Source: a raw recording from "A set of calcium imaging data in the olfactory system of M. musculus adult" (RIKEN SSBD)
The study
The authors use in vivo two-photon GCaMP imaging (Olympus FV1000) at several levels of the adult mouse olfactory system: sensory neuron cell bodies, their axon terminals in glomeruli, and mitral/tufted (M/T) cells. They compare activity during nasal airflow and during odors.

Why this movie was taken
It is one of a series of repeated trials of field anterior3 at different airflow rates (50, 100, 200 and 300 among the listed files); this is rate 200 (probably mL/min), trial 3. It films M/T cell dendrites in olfactory bulb glomeruli in a living mouse; GCaMP (variant not recorded) brightens when calcium rises. Both panels show the same 509 x 509 µm field, 1.99 µm per pixel. Left: fluorescence in gray, fixed contrast, lightly smoothed. Right: dF/F against the mean of 0-9 s, 4 µm blur, detector offset not subtracted: black no change, red +30%, yellow +80%, white +150% or more, blue -25%, cyan -50%. 104 frames, 0.429 s apart, 3-frame running mean, 0.0 to 44.2 s of a 45 s recording. Stimulus times are not recorded; onset at about 13 s is only inferred from other sampled trials, and the end is unknown. There is no motion or bleaching correction. The scan cannot resolve sniffs; fast flicker or banding may be aliasing.

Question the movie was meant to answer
Does calcium in M/T cell dendrites change during nasal airflow at this rate, and if so where, when and in which direction?

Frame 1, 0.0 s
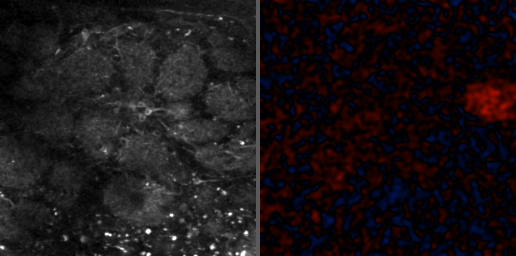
Mitral and tufted cells, the output neurons of the olfactory bulb, each send an apical dendrite into a single glomerulus, where its tuft receives glutamate from sensory axons expressing one odorant receptor type. GCaMP in the tufts makes each glomerulus a rounded patch of dense neuropil, roughly 100 µm across, separated by darker gaps. Small ring-like bodies with processes between the glomeruli are probably superficial tufted or other labelled juxtaglomerular cells whose nuclei exclude GCaMP.

When a tuft is excited, calcium enters through voltage-gated channels and NMDA receptors; periglomerular inhibition can reduce that drive. In other work, rodent sensory neurons report mechanical stimuli as well as odorants [PMC12506969], so airflow itself may excite some glomeruli and, through local inhibition, suppress others. This trial tests that.

The bulb is now before the inferred airflow onset, yet it is not uniformly silent: one glomerulus at the edge of the field sits about 11% above its own 0-9 s mean, up to 18% in places, filling its neuropil, while its neighbours stay within a few percent of baseline. That confinement fits ongoing activity shared by the tufts of one glomerulus, perhaps driven by breathing or spontaneous tufted-cell bursting. Because that mean includes later frames, its calcium must fall below this level before 9 s.

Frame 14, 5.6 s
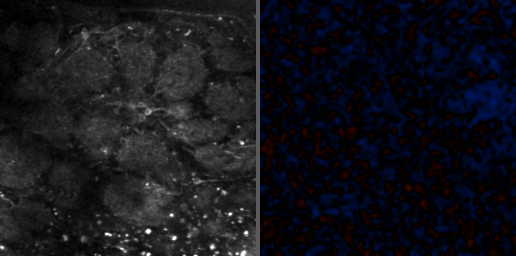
The active glomerulus at the edge of the field has ended its burst. Its tufts return to their baseline mean within about a second, then hover around it, dipping about 3% near 1.7 s, recovering to about 2% above by 2.6 s and lying about 5% below it now. So the starting elevation was a brief event rather than a sustained state. The whole patch falls together, as expected if tufts sharing one glomerulus lose a common drive and clear their calcium by pumps and exchangers; frame averaging and GCaMP kinetics blur the true rate.

The present dip could mean less spontaneous or breathing-linked input, or more periglomerular inhibition. It is weak, and decreases of 1-3% extend into much of the neighbouring neuropil, so aliased breathing or slight focus drift could contribute. Two other glomeruli rise by only 3-4% for about a second, one near 1.3 s and one near 4 s; the rest show no sustained change, giving a mostly quiet pre-airflow reference.

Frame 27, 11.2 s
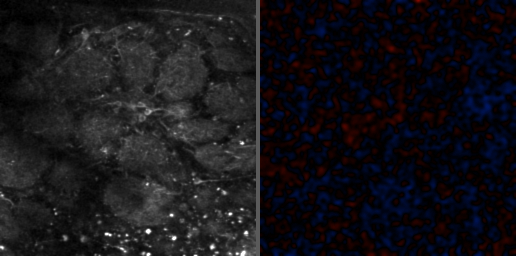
A second glomerulus at the edge of the field, next to the strong band of labelled neuropil beside the first, produces its own brief calcium event before the inferred airflow onset. Its tufts begin to rise near 8.6 s, stand about 5-6% above baseline from 9.0 to 9.4 s, locally 10%, and are back at baseline by 10.3 s. The rise largely fills this elongated glomerulus while most neighbours stay flat, which fits a short spontaneous or breathing-linked burst shared by tufts of one glomerulus better than a field-wide focus shift. The event holds for about three averaged frames and then vanishes, as a burst confined to roughly one recording frame would, so its true size may be near 15% and its true duration under half a second.

The first glomerulus recovers from its dip by about 7.3 s, then drifts about 3% below baseline again by 11.2 s, so that decrease was not sustained suppression. Together these fluctuations show that the resting bulb can generate brief averaged changes of about 5-10% without the stimulus; an airflow response should be larger, longer or consistently timed to stand apart from them.

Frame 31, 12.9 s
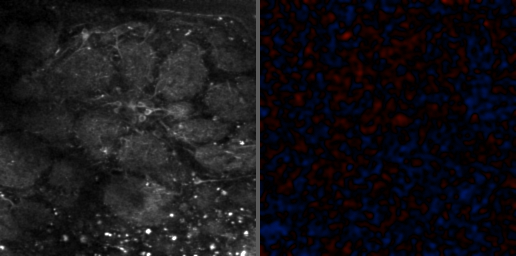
The tufts are still at rest as the inferred airflow onset approaches: between 11.2 and 12.9 s, no glomerulus produces a rise that fills its neuropil and outlasts the frame-to-frame flicker. The second glomerulus stays within about 2% of baseline after its brief event, so that burst did not recur or recruit its neighbours.

The only localized feature is the first glomerulus, which remains 2-3% below its 0-9 s mean throughout. Its tufts are probably receiving little spontaneous or breathing-linked input. Its early burst raised the reference mean by about 1%, so part of this small decrease is simply its quiet level rather than active inhibition.

Faint broad increases and decreases elsewhere stay within about 3% and shift between frames without respecting glomerular borders, so they fit noise or aliased breathing movement better than tuft calcium. There is no detectable airflow response yet.

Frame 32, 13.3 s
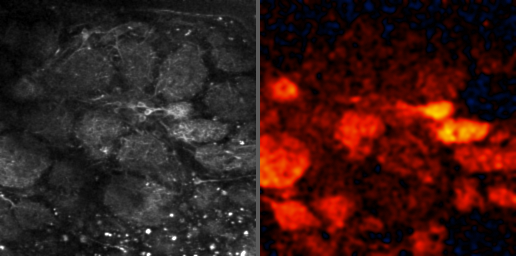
Many glomeruli begin to be strongly excited, almost together, at the inferred airflow onset. Within one frame interval, calcium rises about 25-35% in several separate glomeruli and 55-60% in two neighbours beside the central cluster of labelled cells. Fine processes from that cluster toward the smaller of these two glomeruli also brighten by about 20%, so they probably belong to tufted cells with tufts there. Because the running mean has probably gained only one new recording frame, the underlying jump may be nearly three times larger.

The rises fill whole tufts and stop at glomerular borders while landmarks stay in place, which rules out simple focus drift. Synchrony across separate glomeruli fits a shared nasal input, probably sensory axons releasing glutamate and depolarizing the tufts; mechanical drive and trace odorants cannot be separated here.

The three large glomeruli on the far side of the labelled cells rise only 6-9%, but this is mostly scan timing: they were among the first lines scanned, before the input had built up. The first edge glomerulus is a truer exception. It is scanned at about the same time as the smaller strong one yet stays at baseline, so its drive is weak or late, as it also is in repeat trials.

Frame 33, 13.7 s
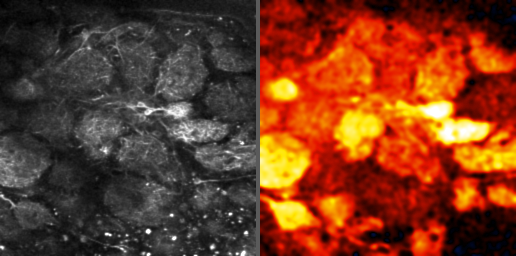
The excitation deepens and recruits nearly every glomerulus in the field. Tufts in the strongest pair reach about 130-135%, with parts at the display limit, and the other early responders reach roughly 65-90%. A doubling is expected as the running mean takes in a second post-onset frame, so these early responders need not be accelerating. The three large glomeruli that were barely raised at 13.3 s now stand about 30-50% above baseline. Their several-fold gain is mainly what the scan order predicts, because this is the first frame in which their lines were read well after onset; it does not show slower drive or delayed tuft-to-tuft excitation.

The processes and probable tufted cells joining the smaller strong glomerulus also brighten, to about 70%, consistent with calcium entry during spiking. Diffuse increases between glomeruli may come from fine dendrites or out-of-focus fluorescence.

Selectivity at 13.3 s therefore reflected timing, but amplitude differences remain. The weak glomerulus next to the bright puncta reaches only 17%. The first edge glomerulus rises to 18% with no suppression; it trails a neighbour scanned at about the same time by up to one frame, so this lag is probably biological.

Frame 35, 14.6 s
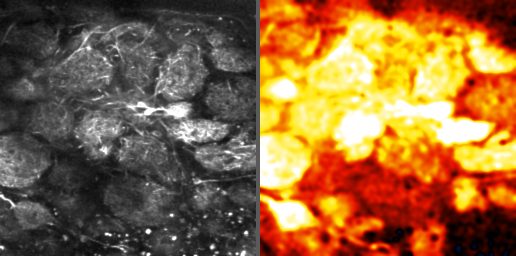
The excitation is now nearly field-wide and at its peak. The three large glomeruli go from about 55-90% at 14.2 s to 75-125% by 14.6 s. This further gain is mostly the average filling up, since at 14.2 s it still includes the onset frame in which their lines were scanned too early; once that is allowed for, their calcium was close to its plateau within about half a second of onset. Some small glomeruli near the bright puncta no longer gain after 14.2 s. The strongest pair exceeds the display range, hiding its course, and the glomerulus beside the probable tufted cells and two small edge glomeruli now also reach about 140%. Because detector offset dilutes dim tissue, those dim edge glomeruli may be responding as strongly as the pair.

The first edge glomerulus proves to be a late and moderate responder: it goes from about 20% to 40%, then 55%, filling its tuft. Its earlier dip therefore did not prevent recruitment. The weak glomerulus by the bright puncta is not lagging; it stops at about 25%, so its tufts receive little drive. The probable tufted cells reach about 140%, consistent with spiking output. No glomerulus shows suppression.

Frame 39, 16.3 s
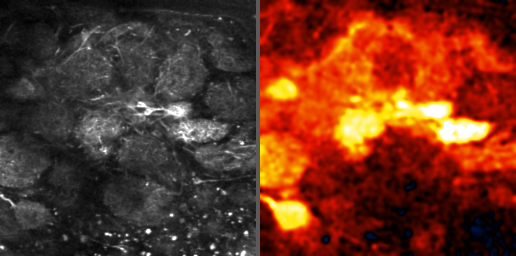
The excitation peaks and then collapses across most of the field, but glomeruli recover unequally. The decline begins by 15.0 s in the weaker tufts: the first edge glomerulus falls from 55% to about 20%, the glomerulus between the strong responders and the weak one falls from about 60% to 15%, and the weak one returns almost to baseline. The large glomeruli drop to roughly 25-45% and the large edge one from about 125% to 55%, while landmarks stay in place.

Both members of the strongest pair remain near 135-140%. The display range hides most of their fall, but their fluorescence shows that both have lost about a quarter of their peak, and the nearby probable tufted cells are down to about 105%. Two other strong responders have kept about two thirds of their peak, so persistence is graded rather than special to the pair. These tufts may receive longer-lasting sensory input or keep firing.

Elsewhere, calcium clearance is outpacing entry. The drive has weakened, through the end of an initial burst of input, receptor adaptation or periglomerular inhibition; without stimulus times these cannot be separated. No glomerulus shows a clear fall below baseline.

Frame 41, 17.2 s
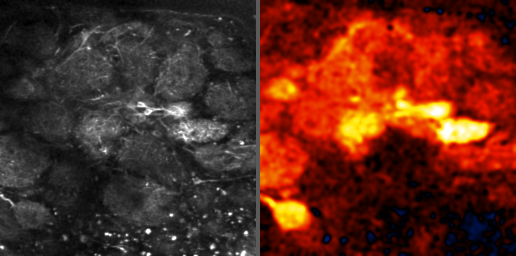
Calcium keeps falling in the strongly excited tufts, while several weaker glomeruli have levelled off. The larger glomerulus of the strongest pair slips from about 140% to 120%, its smaller partner from about 135% to 115%, and the probable tufted cells from about 105% to 80%. The responder beside those cells falls from 105% to 75%, and the large edge glomerulus from about 57% to 37%. Input or firing in the pair therefore outlasted most of the field but is weakening too, so spikes no longer replace calcium as fast as it is cleared.

The three large glomeruli lose only 4-8% in this interval, after their steep earlier fall, which suggests that an initial burst has given way to a lower maintained input. The first edge glomerulus even gains slightly, from about 20% to 23%; this may be a small separate or breathing-linked drive. The second edge glomerulus continues down, to about 28%. The glomerulus between the strong responders and the weak one is almost at baseline. The patchy decreases lie mainly in the dim region of bright puncta, are only about 1%, and are not evidence of tuft suppression.

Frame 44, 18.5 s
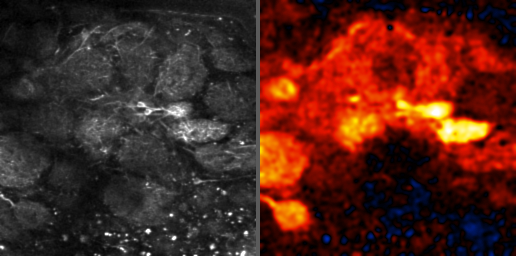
The glomeruli have stopped decaying together: several of the stronger responders now hold or rise while weaker ones keep falling. The large edge glomerulus reverses its decline, climbing across its tuft from about 37% to 46%. In the strongest pair the smaller tuft dips to about 92% at 17.6 s and regains about 110%, while the larger member eases to 105%; the probable tufted cells settle near 65%. The responder beside those cells and the small edge glomerulus decay from about 75% to 55% and then flatten. Because separate glomeruli turn upward within about a second of one another, a slow shared input, perhaps aliased breathing-linked drive, is likely, with local excitation and inhibition setting how much each tuft follows it.

The first edge glomerulus falls from 23% to about 11%, so its late rise was brief. Its opposite course shows that the upturn is not a field-wide brightness change.

The central glomerulus between the strong responders and the weak one, and the weak one itself, lie within about 2% of baseline. Neither is measurably suppressed.

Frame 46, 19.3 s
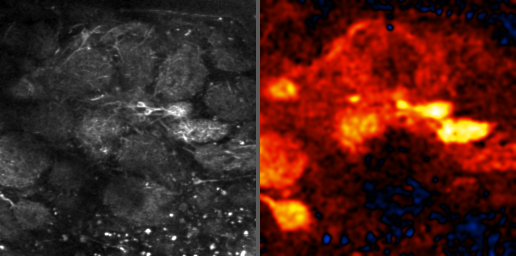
The moderately excited glomeruli lose calcium again, while the strongest ones hold, so sustained activity is narrowing to a few glomeruli. The large edge glomerulus falls from about 46% at 18.5 s to 41% and then 37% by 19.3 s. Its climb was therefore a brief rebound rather than a lasting second response, perhaps one slow breathing-linked volley riding on the decay. The three large glomeruli fall over the same interval, from about 17-31% to 13-26%, which suggests a shared drop in input, although a diffuse out-of-focus signal could add to it.

The strongest pair remains near 100%. Its smaller tuft peaks at about 115% at 18.9 s and then eases, while the nearby probable tufted cells stay near 60-65%. The small glomerulus near the large edge one rises from about 54% to 63%, cresting slightly later than the pair. These tufts probably still receive sensory input or keep firing. The weak glomerulus by the bright puncta stays at baseline, so suppression remains unsupported.

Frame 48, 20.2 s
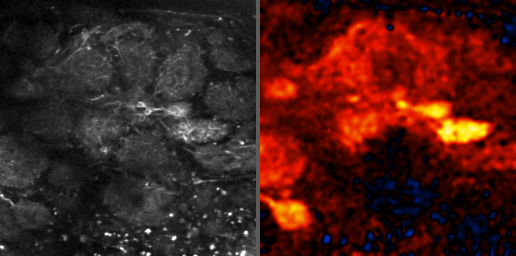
Calcium is now being cleared from the strongest glomeruli too, so the activity that had outlasted the main response is weakening. The smaller tuft of the strongest pair falls from about 100% to 67%, and its larger partner eases more slowly, to around 85%. Their shared direction but different rates suggest that each glomerulus retains its own mix of sensory input and local excitation.

The moderate responders also fall steadily: the one beside the probable tufted cells drops from about 52% to 37%, one small edge glomerulus from 53% to 36%, and the one near the large edge glomerulus from 63% to 54%. The probable tufted cells themselves fall from 60% to 46%. The three large glomeruli stop declining and hold near 14-28%, so the loss is not uniform.

The weak glomerulus by the bright puncta lies within about 1% of baseline, too small a difference to show periglomerular inhibition.

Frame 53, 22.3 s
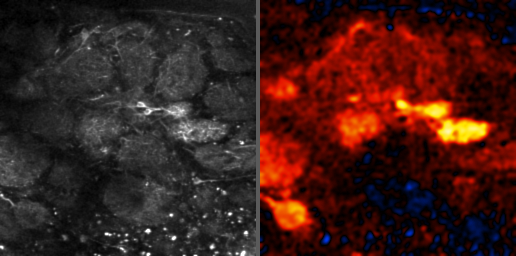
Several responsive tufts regain calcium together rather than continuing to clear it. The smaller tuft of the strongest pair and the probable tufted cells beside it rise from about 68% and 46% at 20.2-20.6 s to about 85% and 59% at 21.5-21.9 s, then ease slightly. The larger pair member recovers from 79% to 86%. The moderate responder beside those cells climbs from about 35% to 43%, and the small edge glomeruli and the second edge glomerulus gain 5-10% over the same period. The decline at 20.2 s was thus a temporary dip, not the end of their activity. This crest comes about 3 s after the one near 18.9 s.

One of the large glomeruli falls meanwhile from about 28% to 19% and another eases from 18% to 14%. These opposite changes, with landmarks steady, argue against a field-wide focus shift. Input to the responsive tufts probably fluctuates, through slow or aliased breathing-linked volleys or bursting.

The first edge glomerulus falls slowly from 11% to 5%. The central and weak glomeruli stay within about 4% of baseline, so sustained inhibition remains unproven.

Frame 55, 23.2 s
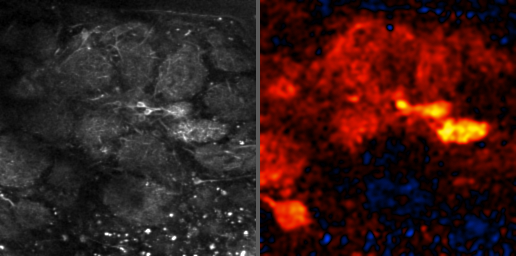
The responsive tufts, including the strongest pair, lose the calcium they had just regained. The glomerulus beside the probable tufted cells falls across its whole tuft from about 40% to 24%, making its last rise a brief rebound. The large edge glomerulus and the small one near it decline to roughly 20% and 40%. In the strongest pair the smaller tuft drops from about 74% to 56% and the larger from 86% to 70%, and the probable tufted cells fall from 56% to 44%. This shared fall suggests weakening input, perhaps a trough between slow or aliased breathing-linked volleys, with clearance outpacing entry. The pair still stands well above the rest, so its tufts probably still receive input or keep firing.

The three large glomeruli do not join the decline as strongly, and one rises from about 14% to 20%, which argues against a uniform focus shift.

The weak glomerulus by the bright puncta is only about 2% below baseline, as is the puncta region itself. A decrease this small and this broad does not indicate periglomerular inhibition.

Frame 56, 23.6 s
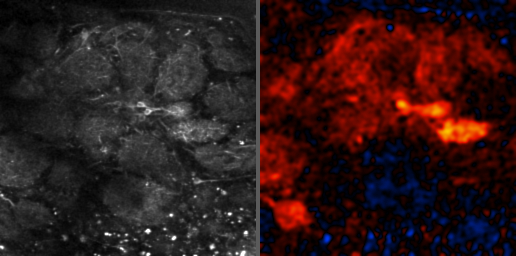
Nearly all the remaining active glomeruli lose calcium together, and faster than before. The larger member of the strongest pair falls from about 70% to 47%. Its smaller partner drops from 56% to 40% and the nearby probable tufted cells from 44% to 34%, as expected if those cells' spiking and their tuft input weaken together. The moderate responder beside them falls again, to about 14%, leaving little of its response except a small spot at its border, perhaps a cell or thick process. The edge glomeruli also fade, the small one near the large edge glomerulus to roughly 26%.

This wider fall supports a shared drop in sensory input, with clearance outpacing entry; in a three-frame average, the drop in the newest recording frame must be larger still. The three large glomeruli dim only slightly, to about 8-16%. They lie toward the start of the scan, so their lines may have been read before the input fell; their smaller loss need not mean that their drive persists.

The weak and central glomeruli are 1-3% below baseline, too little and too diffuse to assign to inhibition.

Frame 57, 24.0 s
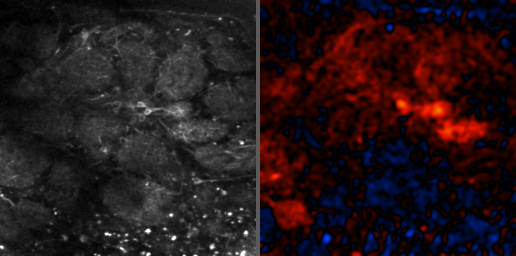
The strongest tufts keep losing calcium at the same steep rate, so the drive that had sustained them has probably stopped rather than merely weakened. The larger member of the strongest pair falls across its whole tuft from about 47% to 25% in one frame interval, nearly the same step as the one before. Equal steps are what a three-frame average makes of one abrupt fall, so the real loss may have occurred within about one recording frame. Its smaller partner falls from 40% to 31% and the probable tufted cells from 34% to 24%; they may clear calcium more slowly or fire a little longer. The small glomerulus near the large edge one falls to about 16%, the large glomeruli to roughly 5-11%, and the moderate responder beside the cells is nearly at baseline.

A drop shared by strong and weak responders suggests lost sensory input: either the airflow ending, about 10 s after the inferred onset, or another breathing-linked trough. A rebound would favour the trough.

The weak and central glomeruli lie about 3% below baseline, and so do some gaps beside them. Periglomerular inhibition could contribute, but a decrease that spreads beyond tuft borders also fits slight drift or less out-of-focus signal.

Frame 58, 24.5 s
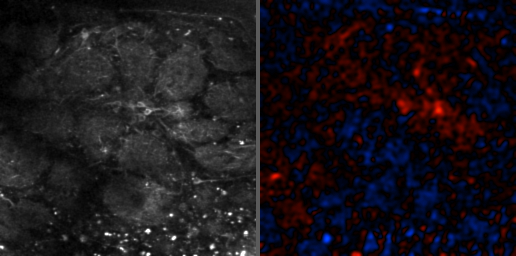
The sustained response has almost ended, including in the glomeruli that had held it longest. The larger member of the strongest pair loses most of its remaining calcium across its whole tuft, from about 25% to 7% above baseline, while its smaller partner falls from about 31% to 14% with a brighter core. The probable tufted cells drop with them to roughly 10%, so their spiking has probably slowed or stopped along with the tuft input, leaving residual calcium to be cleared.

The small glomerulus near the large edge one falls to about 5%, and the large ones to 1-4%. No rebound appears, so airflow ending gains support over a brief breathing-linked trough, though one frame cannot settle it. The running mean spreads an abrupt loss over about three frames, so the true fall may be faster.

The moderate responder beside the cells is now about 3% below baseline, and the central, weak and first edge glomeruli are 2-4% below. Post-excitatory inhibition is possible, but such shallow, border-crossing decreases also fit drift or a raised reference.

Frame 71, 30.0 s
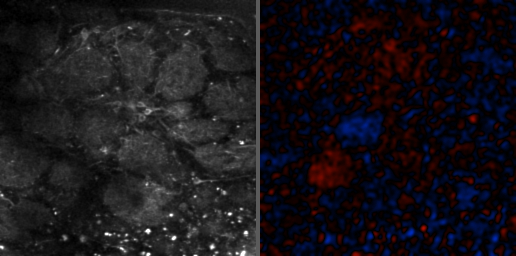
The main response has ended, leaving two neighbouring glomeruli in opposite states. The larger member of the strongest pair is at baseline by 25.3 s, while a core in the smaller tuft, about 8% then, fades by about 27 s. A single small process bordering one large glomerulus stays active longer, with its core peaking near 35% at 25.3-25.7 s. The absence of rebound over more than 5 s favours airflow ending over a breathing trough.

The moderate responder beside the probable tufted cells falls about 7% below baseline by 24.9 s and stays there through 30.0 s. The decrease follows its tuft and begins as its response ends; repeat trials at this rate show it too, so drift is an unlikely cause. Its tufts have probably lost resting drive through lasting periglomerular inhibition, depressed sensory input or after-hyperpolarization.

The dim glomerulus next to the large edge one rises from about 2% to 8-9%, slightly earlier on one side, between 25.7 and 27.0 s, and holds near 8% at 30.0 s. The same delayed rise occurs at the same time in repeat trials, which makes chance spontaneous input unlikely; disinhibition or a delayed, slow input could drive it. A 3-4% rise in one large glomerulus is too weak and diffuse to assign to tufts.

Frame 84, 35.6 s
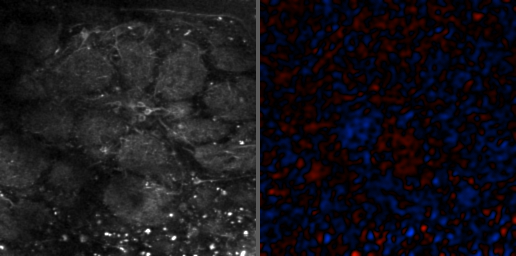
Of the two leftover responses, the delayed excitation fades while the decrease persists. The moderate responder beside the probable tufted cells stays below baseline throughout, at about 6-7% until 32 s, 4-5% at 33-35 s and 6% again at 35.6 s, still confined to its tuft. A decrease lasting more than 10 s makes after-hyperpolarization alone unlikely; reduced sensory input or lingering periglomerular inhibition fits better, though neither is measured here.

The dim glomerulus beside the large edge one loses its delayed excitation unevenly, from about 8% to 3% at 33.0-33.5 s, back to 5% near 34 s, then to 2% at 35.6 s with a remnant on one side. Because its excitation declines without a matching recovery next door, a direct disinhibitory link between the two is not supported.

The glomerulus between the suppressed one and the weak one by the bright puncta shows a faint rise of 2-3% through most of this interval. It recurs over the same seconds in repeat trials, at 4-6%, so it is probably a weak delayed response rather than random ongoing activity. The diffuse 4-5% rise in the large glomeruli subsides after about 31.5 s.

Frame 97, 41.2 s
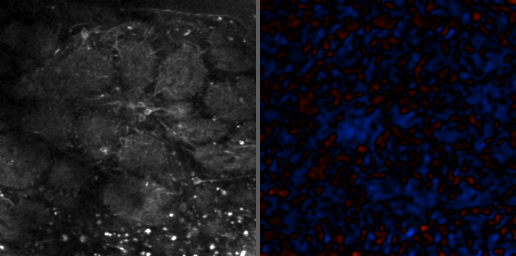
The bulb stays near rest, but the moderate responder beside the probable tufted cells does not recover. It lies about 6% below baseline at 36.5-37.3 s, about 4% below at 37.8-39.0 s with a smaller core, and 6-7% below again by 40.3-41.2 s. Its depth fluctuates without a steady return to rest. About 16 s after the dip first appeared, these tufts probably still lack some resting input, through depressed sensory release or continuing periglomerular inhibition.

The glomerulus between it and the weak one by the bright puncta loses its faint rise and stays within about 1% of baseline from 36.9 s. The dim glomerulus beside the large edge one keeps only a trace of 1-3%.

Shallow decreases appear elsewhere and come and go: the weak glomerulus is 3% below at 37-38 s, about 1% below at 39.5 s and 4% below at 41.2 s, when the first edge glomerulus and several gaps also dim. A decrease that reverses is not bleaching, and its breadth fits slow focus or brightness drift, or fluctuating resting input, better than new inhibition. The same broad dimming may deepen the local dip slightly.

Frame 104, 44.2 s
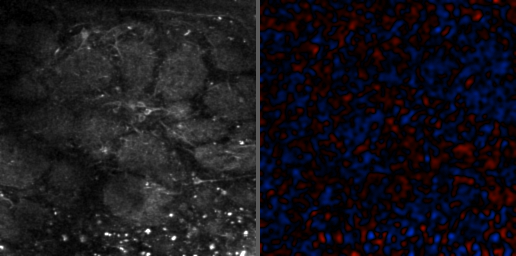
The suppressed glomerulus beside the probable tufted cells moves only part of the way back toward its resting calcium as the trial ends. Its dip still fills much of the tuft at 41.6-42.1 s, at about 6%, narrows to a core of about 5% by 42.9 s, and is a patchy 4% by 44.2 s. Resting input may be starting to return after nearly 19 s, but this dip has been this shallow before and deepened again, so lasting recovery is not shown.

The shallow decrease over the weak glomerulus by the bright puncta also eases, to about 1%, as slow focus or brightness drift would allow.

Only in the last frame do the second edge glomerulus and a small one beyond it show a patchy rise, of about 2-5%. Weak spontaneous activity is possible, but one noisier frame cannot establish an event, and other glomeruli along that edge are 4-5% below baseline. No tuft shows a clear second response: the large, glomerulus-specific excitation remains confined to about 13-25 s.

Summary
Mitral and tufted (M/T) cell tufts share sensory input within each glomerulus, so calcium tends to rise and fall glomerulus by glomerulus. Before 13 s the bulb was mostly quiet, with brief events of about 11% and 6% in two edge glomeruli (0 s and 9.0-9.9 s). From 13.3 s nearly all glomeruli were excited almost together; much of the apparent spread in onset is scan order, though one edge glomerulus was late even against a neighbour scanned with it. By 14.6 s most stood 60-145% above baseline, while the weakest reached only 25%. Most lost much of their calcium by 16.3 s, probably through sensory adaptation or local inhibition.

The strongest pair, linked to probable tufted cells, stayed above 55% until about 23 s, with slow fluctuations about 3 s apart shared with several other responders. Nearly all remaining signals then collapsed between 23.6 and 24.9 s, as if input ended abruptly. Afterwards one former responder stayed 4-7% below baseline, and one dim glomerulus rose again by 8-9% at 27-30 s. By 44.2 s the field was close to rest, with no second response.

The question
Yes for the change, with limits on its cause. Calcium in M/T tufts increases in nearly all glomeruli from 13.3 s, peaks near 14-15 s, and remains raised to different degrees until about 24 s. The frames at 13.7, 19.3 and 24.0 s show the broad onset, narrowing and collapse against the quiet frame at 0.0 s. Rises that fill tufts while landmarks stay in place are not focus drift, and three other trials at this rate repeat the time course. No glomerulus shows convincing suppression during the main response; the one clear decrease follows it.

Attributing the change to airflow rests on inferred timing, and mechanical drive cannot be separated from trace odorants. One trial at rate 50 reached similar peaks in most glomeruli but was nearly back to baseline by about 19 s, and one at rate 300 held higher, so the maintained phase may depend on rate. Detector offset makes amplitudes only approximate and understates dim glomeruli.

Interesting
1. Duration differs in a graded way. At 16.3 s the strongest pair and its neighbouring cells kept about three quarters of their peak, two other strong responders two thirds, the large glomeruli about a third and the weakest a fifth. Sensory axons may adapt differently, or tufted cells may keep firing; slice work found little direct excitation between tufted cells within a glomerulus [PMC8664379], which favours input. The difference is clear; its cause is unknown. Image axon terminals and tufts together, then block local glutamate signalling.

2. The moderate responder beside the probable tufted cells falls below baseline as its response ends, and is still about 4% below at 44.2 s. The dip recurs in repeat trials, was deeper (11%) in the rate 300 trial and began earlier in the rate 50 trial when that response ended, so it follows the response rather than drift. Lasting periglomerular inhibition or depressed sensory release could explain it. Confidence that it is real is high; the mechanism is open. Image sensory terminals and block GABA receptors.

3. The edge glomerulus that burst at 0.0 s is among the weakest responders at 13.7 s and starts late in every trial checked. Its resting activity may come from breathing or intrinsic bursting rather than the inputs recruited here. The late start is repeatable, but the link to resting activity is weak, because the burst was a single event not seen before onset in five other trials. Record respiration with faster scanning, and compare naris occlusion.

